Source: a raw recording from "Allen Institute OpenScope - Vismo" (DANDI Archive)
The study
Awake head-fixed mice on a running wheel watch moving random dots while a multiplane two-photon microscope records V1 and higher visual areas. A circular patch (figure) and a background are shown alone or together, to ask how cortical cell types and areas process visual motion and figure-ground interactions.

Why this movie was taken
It is one excerpt of many recordings, not chosen for what it shows. Mouse 731327 (male, Pvalb-Cre;Ai162) expresses GCaMP6s in parvalbumin (PV) inhibitory interneurons; brightening reports calcium rises that follow firing. Left: V1, 257 µm deep. Right: rostrolateral area RL, 255 µm deep, recorded together. There are no dots until 6.9 s, then 1 s of moving dots every 1.5 s, with varied patch diameter (146 to 460 px) and direction; only the 26.4 s onset is background alone. Mean running speed is 0 until 17.5 s, then rises to 20 cm/s at 30 to 32.5 s and falls to 2 to 4 cm/s in the last 5 s, so running overlaps the stimuli. The clip lasts 49.69 s (158 frames, about 0.31 s apart, each averaging 3 raw frames, lightly smoothed); pixels are 0.936 µm. Planes were motion-corrected; contrast is fixed separately per panel. Two of eight planes are shown, and orientation may be rotated or mirrored.

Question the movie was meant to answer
Does PV-cell fluorescence in V1 and RL change with the dots or with running, in which cells, and when?

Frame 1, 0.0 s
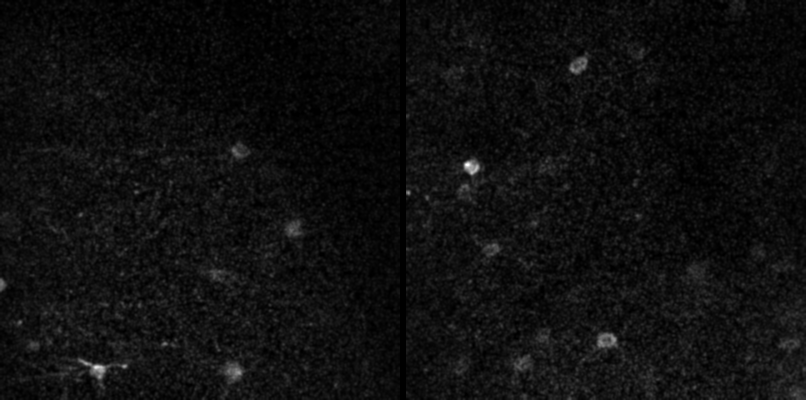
Parvalbumin interneurons, the fast-spiking inhibitory cells of cortex, are sampled here in V1 and area RL at a depth that is probably layer 2/3. Only these cells carry GCaMP6s, so the far more numerous excitatory neurons are present but unseen, leaving a few somata scattered through dark neuropil. From other work, PV cells, many of them basket cells, pool input from many nearby pyramidal cells and inhibit pyramidal somata within milliseconds, which sets the gain of visual responses; GCaMP6s reports their firing as calcium rises lasting a second or so. The experiment will ask whether moving dots, locomotion, or both recruit these cells, since running also changes arousal and cortical gain.

At this moment the mouse is still and no dots are shown, so the frame gives a resting reference. In V1, one soma with processes reaching out to both sides is brightest, while a few others glow weakly. In RL, several cells appear as rings because the indicator stays mostly out of the nucleus, and one compact soma is brighter than its neighbours. These differences could reflect ongoing firing, but also indicator level or how the plane cuts each cell, so only changes over time will report activity.

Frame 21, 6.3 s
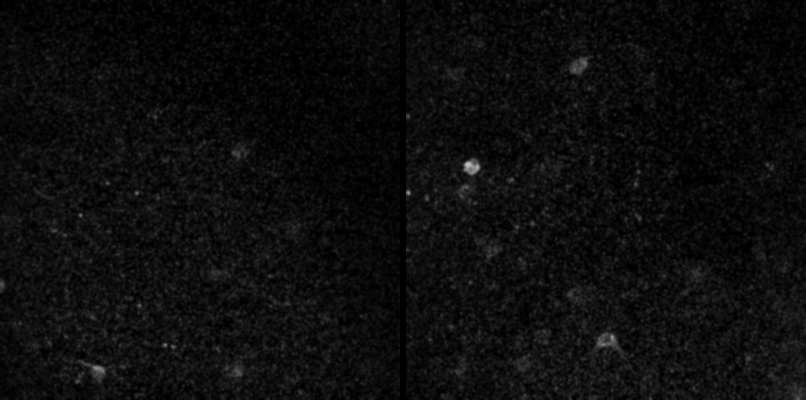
PV interneurons in both areas become quieter while the mouse sits still without dots, so the first frame was not a settled baseline as I had treated it. In V1, the round soma near the process-bearing cell loses most of its GCaMP6s signal between 0.9 and 4.1 s, and another soma fades almost into the neuropil by 6.3 s. Several RL cells also dim, but the compact bright soma changes little.

The likely cause is calcium being cleared as firing falls from an earlier, more active state, perhaps as arousal or local excitatory drive wanes. The decline lasts several seconds, longer than the decay expected from one brief burst, so firing probably tapered off gradually.

A small focal shift could contribute: the lower ring-shaped RL cell becomes an arch with processes below it, and the V1 cell's processes fade. The steady RL soma argues against uniform bleaching. Visual responses should be judged against this lower level.

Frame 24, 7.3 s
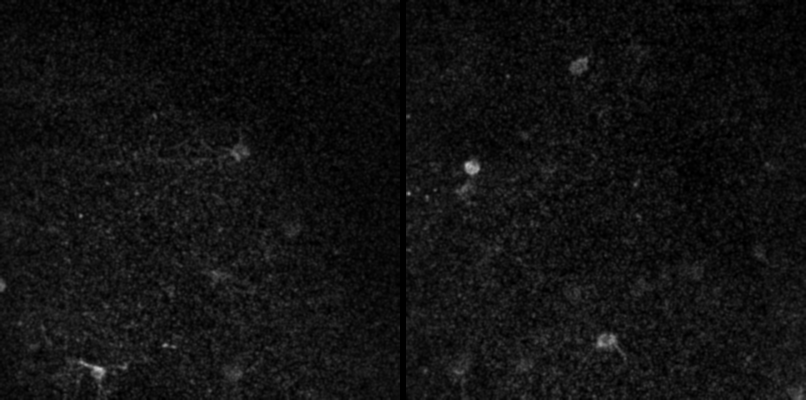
V1 PV interneurons begin to brighten as the first moving dots appear at 6.9 s, consistent with visually driven recruitment, since the mouse is still. The clearest early change is in the V1 neuropil, which lifts in the first frame after onset and again at 7.3 s. The process-bearing cell shows arms on both sides by 7.0 s, and the upper soma gains signal and fine processes by 7.3 s. The round soma near the process-bearing cell stays dim, so recruitment is not uniform.

Dots probably excite PV cells through thalamic and local pyramidal input. Calcium can rise quickly in their thin dendrites because these have a large membrane area for their volume, which may explain why processes and neuropil stand out before the somata brighten much.

RL changes less: the compact soma is nearly steady, while the arch-shaped cell looks rounder again with a process below. The faint lift across RL is no larger than in the cell-free margin of V1, so stray screen light or out-of-focus fluorescence can explain it; the V1 neuropil rises about twice as much. One onset cannot establish the timing, and a small focal shift remains possible.

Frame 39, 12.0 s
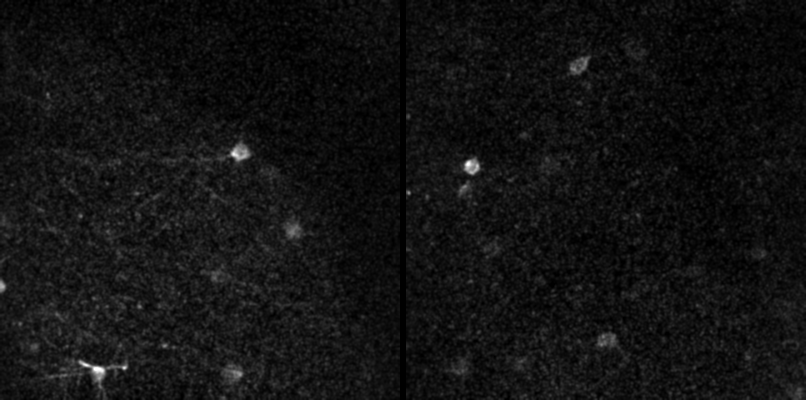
V1 PV interneurons rise with the first two dot presentations, sag through the third, and rise again with the fourth, while the mouse stays still, so running cannot explain the change. The upper soma is already severalfold above rest by 8.2 s, with a long process lit to one side, and neuropil peaks near 8.9 s. Both have fallen by 9.8 to 10.1 s, and the neuropil stays low through the third presentation. By 12.0 s, 0.6 s into the fourth, the upper and side somata, the process-bearing cell and the neuropil have all gained.

The third presentation was the first patch shown without background dots (9.9 s), whereas the others combined patch and background. V1 cells here may therefore need motion outside the patch, perhaps because their receptive fields lie there, although a single sequence cannot separate this from patch size. The round soma I called unrecruited is modestly brighter too, while the central V1 soma fades after 9.5 s, so responses differ between cells.

RL follows another course. Its compact soma dims by about a third by 8.2 s, showing a darker centre, then nearly doubles between 9.8 and 12.0 s, beginning around the patch-alone presentation; the lower cell dims and loses its process. Activity could underlie these changes, though the darker centre leaves a small focal shift possible.

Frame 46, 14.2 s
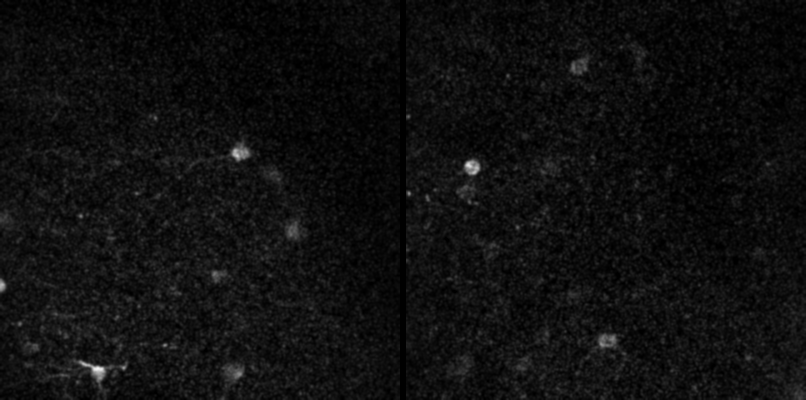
V1 PV interneurons let part of their shared rise fall away while their somata stay active. Fine processes and the surrounding neuropil are strongest at 12.0 to 12.3 s, late in the fourth presentation, when the upper cell shows a second, oblique branch. They dim by 12.7 s and do not fully return during the fifth presentation (12.9 to 13.9 s). The upper soma loses about a quarter of its signal, and the process-bearing cell stays bright.

Thin dendrites probably clear calcium faster than somata, so they follow recent drive more closely. The weak fifth response came from a smaller patch with background dots moving at right angles to it, so adaptation, patch size and direction could all contribute. The central V1 soma is slightly clearer by 13.6 s, against the neuropil trend, so a small focal shift remains possible.

RL still shows no clear locking to the dots: its compact soma keeps most of the level it reached by 12.0 s. The lower cell is slightly clearer at 14.2 s, with a faint curved process, so its earlier dimming was not lasting.

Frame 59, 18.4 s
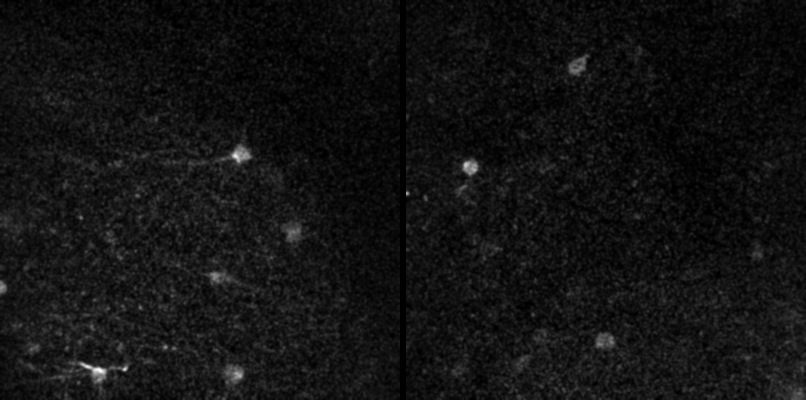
V1 PV interneurons quiet down to a low at 15.5 to 15.8 s, in the gap after the sixth presentation, then re-engage in two steps. The upper soma has then lost its long process and about half its 12 s signal, and the central soma is faint. From the seventh presentation (15.9 s) the upper soma recovers by more than half by 17.1 s, before running is recorded. The decline was therefore not a steady loss of response to continued dots, although adaptation or sensitivity to patch size and direction may have deepened it.

The second step is broader. By 18.4 s, late in the eighth presentation, the upper cell's long process, the central soma with processes on both sides, the round soma and the surrounding neuropil are all brighter. Dots plus rising arousal could drive this, since arousal often precedes locomotion in other work; one episode cannot separate them.

Movement may contribute: the process-bearing cell's arms stay bright while its soma dips near 17.4 s, and different branches of the upper cell appear at different times. In RL, the upper cell becomes a sharper ring with a short process, but the compact soma gains little, so general recruitment there is not evident.

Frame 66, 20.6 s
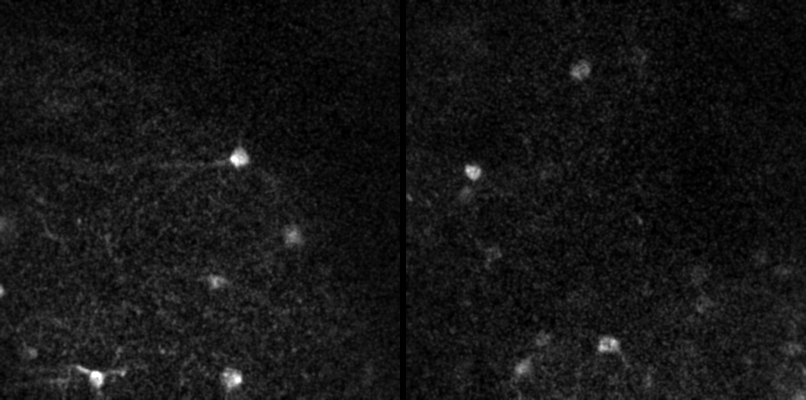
PV interneurons in both areas now become more active as the mouse keeps running, and RL joins in as a group for the first time. Its lower cell about doubles from 18.4 to 20.6 s and shows a short process. A neighbour that was barely visible becomes a distinct soma, and faint cells appear nearby. In V1, the central soma rises most sharply and peaks at 19.9 s, while the upper soma, the round soma and the process-bearing cell's body also brighten strongly.

The start falls near the ninth presentation (18.9 to 19.9 s), and several rises continue through the gap, so a sustained change in state fits better than separate responses to each dot onset. In other work, locomotion raises V1 PV-cell activity both in darkness and during visual stimulation [PMC5030095]. Arousal-related input plus stronger pyramidal drive is a plausible cause, but dots continue throughout.

Tissue movement is a real alternative for part of this: somata in both areas shift together, the RL upper ring fills in, and the long V1 process vanishes at 19.0 s, then returns. The RL compact soma again gains little, so recruitment there remains selective.

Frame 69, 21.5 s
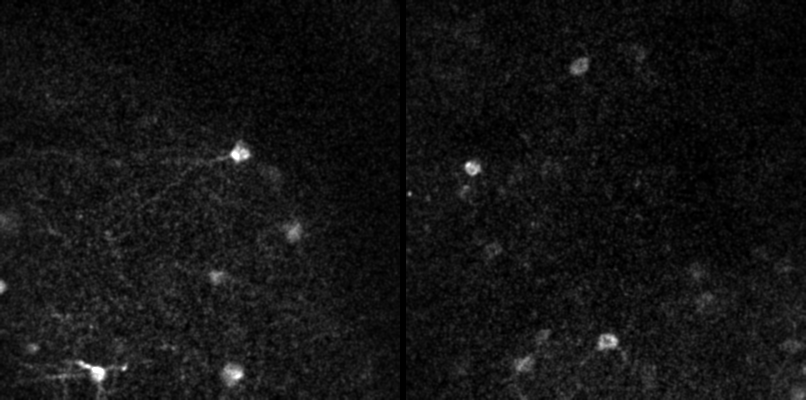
V1 PV interneurons gain further during the tenth dot presentation (20.4 to 21.4 s), while RL cells hold or slightly extend their raised activity as the mouse runs. V1 neuropil reaches its highest level so far at 20.9 to 21.2 s, and the process-bearing cell and side soma also brighten. The RL lower cell and its newly visible neighbour remain clear. This presentation combined a patch with background dots, so visual drive added to a running-related state fits V1 better than running alone, although the two cannot be separated in one trial.

Part of the change probably reflects which part of each cell is sampled. The V1 upper cell's long process weakens by 21.2 s as its oblique branch emerges, while its soma stays bright. In RL, the compact soma and lower cell show darker centres by 21.5 s, as expected when the plane crosses the indicator-poor nucleus, and the upper soma narrows. Somata in both areas also shift together, consistent with running-related brain movement, so branch changes alone are weak evidence of activity.

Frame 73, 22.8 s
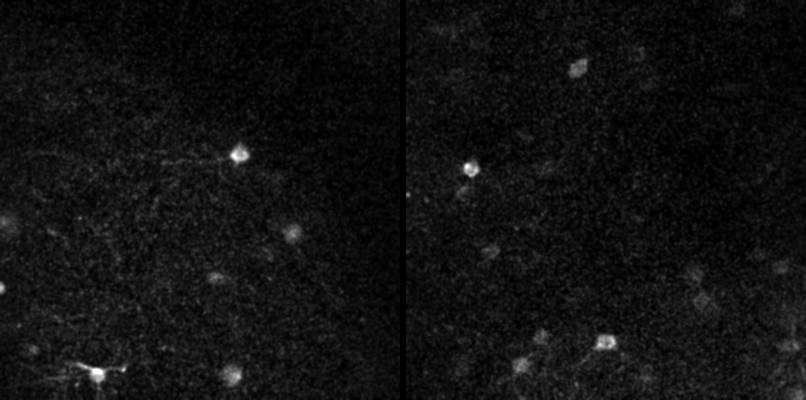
V1 PV interneurons relax during the eleventh dot presentation (21.9 to 22.9 s), while those in RL largely hold their activity. V1 neuropil and fine processes dim from 21.8 to 22.8 s. The round soma loses about 40% of its signal, the side and central somata also fall, and the upper soma dips by about a quarter before partly recovering. RL's lower cell and its neighbours remain clear, and the compact soma returns to its starting level after a brief dip.

This presentation was a patch alone, without background dots, like the one at 9.9 s during which V1 also failed to rise. V1 drive has probably fallen because these cells depend on motion in the background, and the mouse is still running, so running alone does not keep V1 at a fixed level. RL may keep its arousal-related or visual input.

Sampling depth still matters: the upper V1 cell's oblique branch fades by 22.2 s and its long process is clearer at 22.8 s, while RL's lower cell shows different processes in turn. The dimming may therefore be partly focal, but it is shared by cells across the V1 field.

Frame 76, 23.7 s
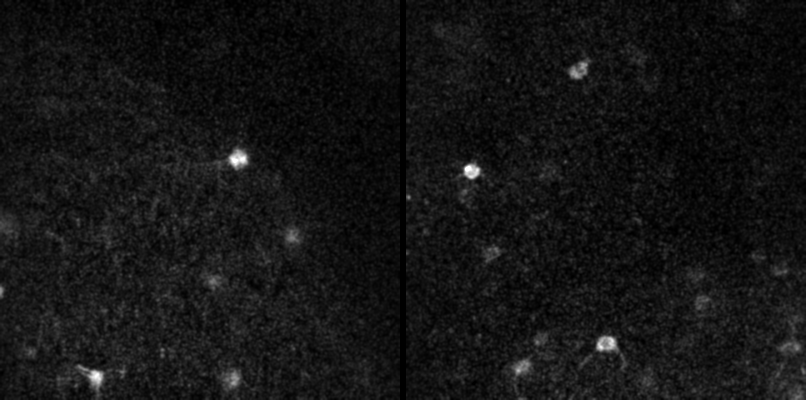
The RL compact PV interneuron brightens sharply, by nearly half between 22.8 and 23.4 s, after holding a moderate level since about 12 s. Its rise starts in the gap before the twelfth presentation (from 23.4 s), so these dots cannot have started it. Stronger running-related drive is plausible, since speed has been climbing. Tissue in both areas also moves sideways by about 5 µm between 22.5 and 23.1 s, so a changed plane may add to the rise. RL's lower cell shows two processes and a darker centre, as expected if the plane crosses its nucleus and dendrites.

V1 cells differ from one another. The process-bearing cell loses signal from its soma and arms by 23.4 s and the round soma dims, while the upper soma recovers. Calcium clearing after the patch-alone eleventh presentation could explain the losses, though the same tissue movement could also hide arms and the upper cell's long process. V1 neuropil then lifts again by 23.7 s, 0.3 s into the twelfth presentation, which includes background dots.

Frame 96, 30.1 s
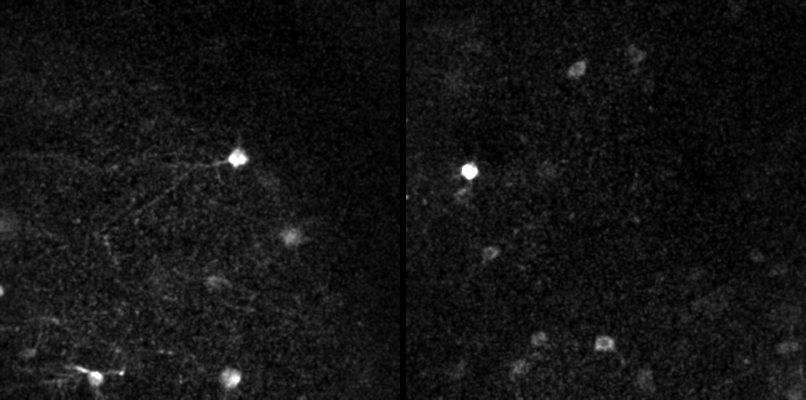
The RL compact PV interneuron keeps gaining signal as the mouse runs faster, while other cells take different courses. Its steepest rise continues to 25.3 s, after which it is nearly at the top of the contrast range, so later growth cannot be judged well. The rise spans several presentations without locking to them, so running state fits better than any one stimulus. The lower RL cell meanwhile loses about 40% of its signal and its paired processes, and several cells on its far side fade. The compact soma's neighbour and a soma beside the upper cell emerge together at 25.3 to 26.0 s.

V1 offers a useful contrast. Its neuropil sags after the patch-alone presentation at 24.9 s, then lifts with the background-alone presentation at 26.4 s. The round soma gains more than half between 26.3 and 27.2 s and stays high; the upper soma rises slightly, but the central soma does not. Background motion therefore seems sufficient to drive part of this V1 population.

A focal shift may explain some of the RL fading, since cells appear and disappear together, but uniform bleaching cannot explain opposite changes. The upper V1 cell's long and oblique processes are both visible at 30.1 s.

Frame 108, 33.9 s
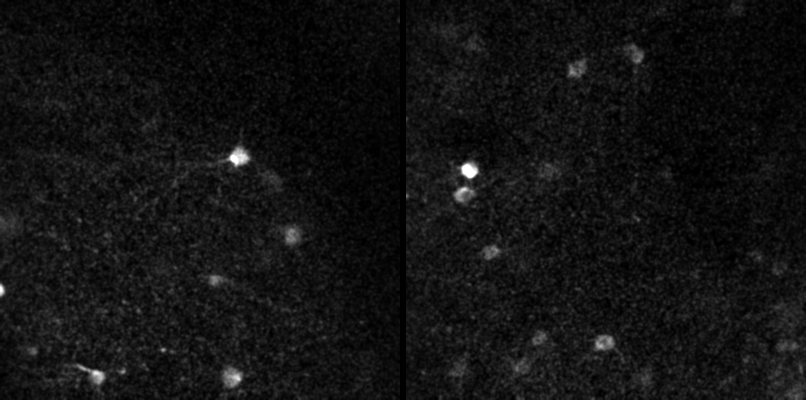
An RL PV interneuron beside the compact soma switches to strong activity soon after 32.4 s, as running passes its peak. It is a faint ring at 32.3 s, roughly doubles at 32.6 s, is nearly four times brighter at 32.9 s, and lights up a process by 33.2 s. The soma beside the upper RL cell and the small soma below the compact one strengthen more slowly over the same second, while the compact and lower cells stay nearly steady. The ring keeps its shape and place as it brightens, so a calcium rise fits better than the cell drifting into focus.

The rise begins within 0.5 s of a patch-alone presentation (32.4 to 33.4 s), so that patch could have driven these cells, but one such event may also be spontaneous or running-related.

V1 moves the other way. Its side soma rises by about a third at 31.3 to 31.6 s, near peak speed, with smaller gains in the process-bearing cell, so fast running or the dots from 30.9 s may add drive. From 32.3 s the process-bearing cell, the round soma and the neuropil fall through the patch-alone presentation, although speed drops only slightly. Reduced visual drive fits this, while the process-bearing cell's loss of most of one arm may be partly focal.

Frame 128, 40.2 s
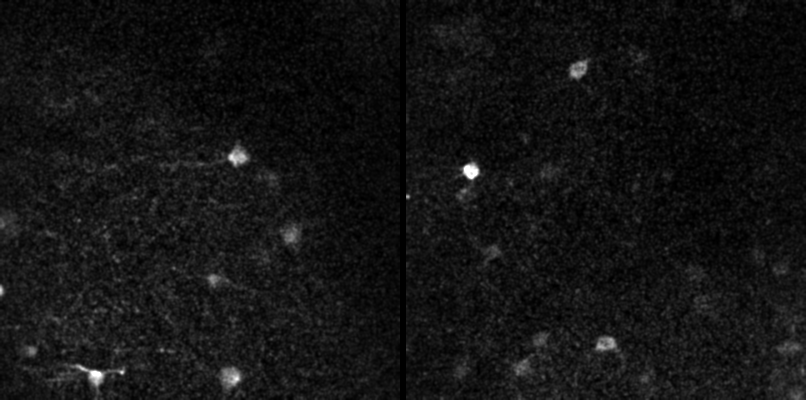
Several RL PV interneurons lose signal together as running comes off its peak. The ring-shaped cell beside the compact soma falls from its 33.9 s level with a half-time of nearly 3 s and is a faint remnant by about 38.5 s. The soma beside the upper cell and the small one below the compact soma hold until about 35 s, then fade. None rebounds at the later dot onsets. A fast rise followed by a slow, smooth fall is what calcium in an active cell would show, probably with firing that tapers off rather than stopping at once. Waning arousal-related drive could explain that taper. The compact soma stays bright and the upper ring gains clearly, by more than half, which argues against uniform bleaching; a slow depth drift could still contribute.

V1 PV cells continue to depend on what is shown. The neuropil keeps dimming through the patch-alone presentation at 33.9 s, reaching a low near 35.1 s. It recovers by 36.4 s, after patch and background appear together at 35.4 s, then gains little with the patch alone at 36.9 s. The process-bearing cell regains both arms and a brighter soma, clearly by 38.0 s, while the upper soma loses about a third by 40.2 s, so single cells need not follow the neuropil.

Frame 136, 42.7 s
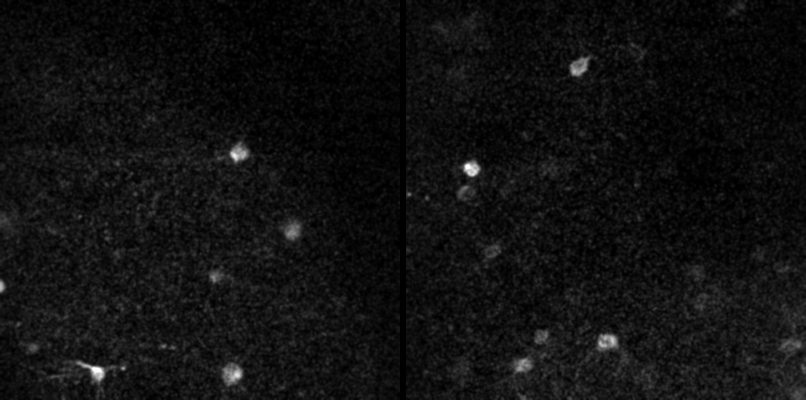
V1 PV interneurons reach a local peak and then lose activity in both somata and processes. The process-bearing cell brightens to one of its highest levels at 41.5 s, after the 39.9 to 40.9 s presentation, and falls by a fifth by 42.7 s. The upper soma loses about 30% from 40.8 s, and its long process is nearly gone. Neuropil dims through the next presentation (41.4 to 42.4 s) even though that one includes background dots, so such dots do not always raise V1 activity. Falling drive as running wanes would fit, and thin processes probably clear calcium faster than somata, but the abrupt loss of the long process after 42.4 s points partly to a focal shift.

In RL, the upper ring rises by about half to its brightest at 41.5 s and then falls back. The compact soma loses about a quarter as speed declines, in line with its earlier rise during faster running. The lower cell and its neighbour gain instead, with paired processes emerging around 41.1 s and fading by 42.7 s. Such opposite changes rule out one common dot response in RL and leave cell-specific activity and a changing plane as explanations.

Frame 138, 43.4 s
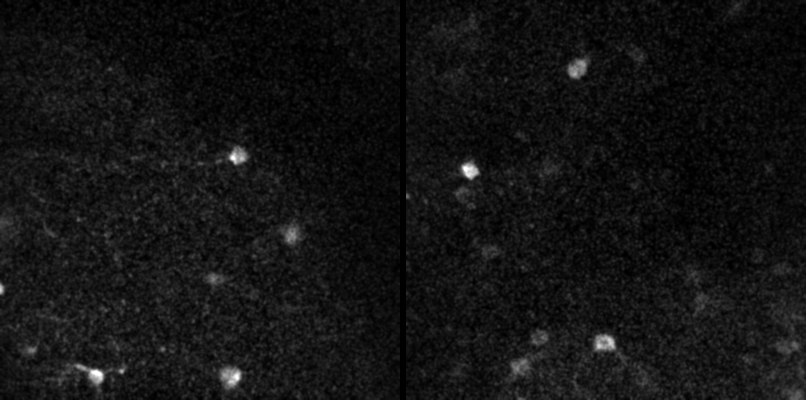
V1 PV interneurons show a modest lift as a new patch-and-background presentation begins at 42.9 s. Neuropil and fine processes brighten at 43.0 and 43.4 s, the upper cell's long process returns, and the round soma gains about a quarter, while the upper and process-bearing somata barely change. Each image averages about 0.3 s, so calcium in thin dendrites had time to respond after onset. Visual drive is therefore plausible, and it comes after a presentation in which V1 dimmed despite background dots, so responses vary from trial to trial.

Focus may add to this: the process-bearing cell's arms shorten as its soma looks rounder, and somata in both areas shift slightly together, consistent with brain movement.

RL shows no matching recruitment. Its upper ring and compact soma look more filled in without a lasting gain, the compact soma's neighbour blurs, and the lower cell brightens a little while showing paired processes at 43.0 s but mainly one at 43.4 s.

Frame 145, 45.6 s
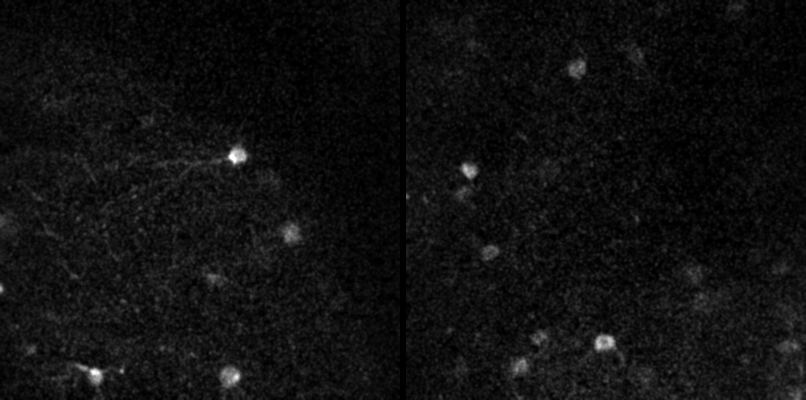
PV interneurons in both areas lose signal as running slows to a few cm/s, after a brief lift in V1. The process-bearing cell's arms, the central soma's processes and the V1 neuropil are clearest at 43.7 to 44.3 s, around the end of the 42.9 to 43.9 s presentation. They then weaken by 45.3 to 45.6 s and do not rise during the next dots (44.4 to 45.4 s), which are a patch alone; the round soma falls by about a quarter. This again fits V1 drive that depends on background motion.

In RL, the compact soma loses about 40% of its signal and the upper ring halves after 44.0 s, with no rebound at the dots. The compact soma falls alongside running speed, reversing the rise it made as the mouse sped up, so waning arousal and local excitatory drive are plausible causes. The lower cell keeps its signal, so the decline is selective.

Sampling depth still complicates this: the V1 upper cell's oblique branch emerges at 44.0 s while its soma brightens, and the small RL soma below the compact one becomes clearer.

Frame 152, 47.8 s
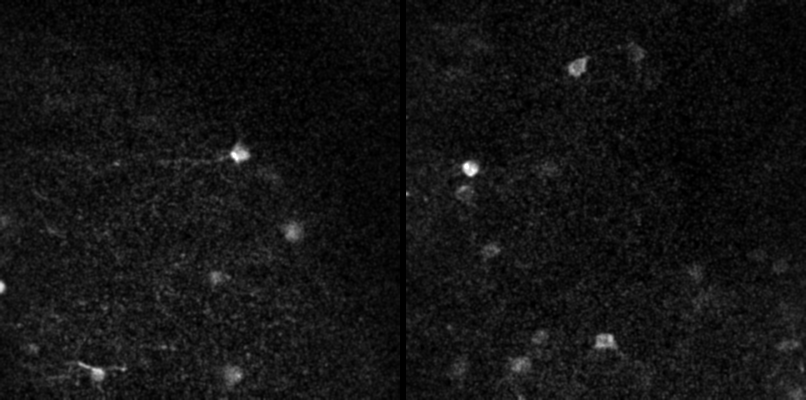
PV interneurons diverge as the mouse runs slowly, with V1 cells losing signal while the RL compact cell gains it. In V1, the round soma falls by nearly half from 45.6 to 46.8 s, through a patch-alone presentation (45.9 to 46.9 s), and stays low as the next dots begin at 47.4 s. The process-bearing cell's soma also weakens. Lower excitatory drive and calcium clearance could explain this, as after earlier patch-alone presentations, although slowing running may add to it. Patch and background dots together from 47.4 s lift the V1 neuropil by 47.8 s, before these somata recover.

In RL, the compact soma nearly doubles from 46.8 to 47.8 s, starting just before the new dots. Its earlier decline was therefore not a lasting loss of activity. A local rise in firing is possible, as running picks up slightly, but its filled-in centre also fits a changed plane through the cell. The upper ring brightens and shows a short process, while the lower cell loses its process and dims slightly.

Tissue in both areas moves sideways around 46 s, and the V1 upper cell's oblique branch fades by 46.2 s while its soma stays bright, so focal shifts probably contribute.

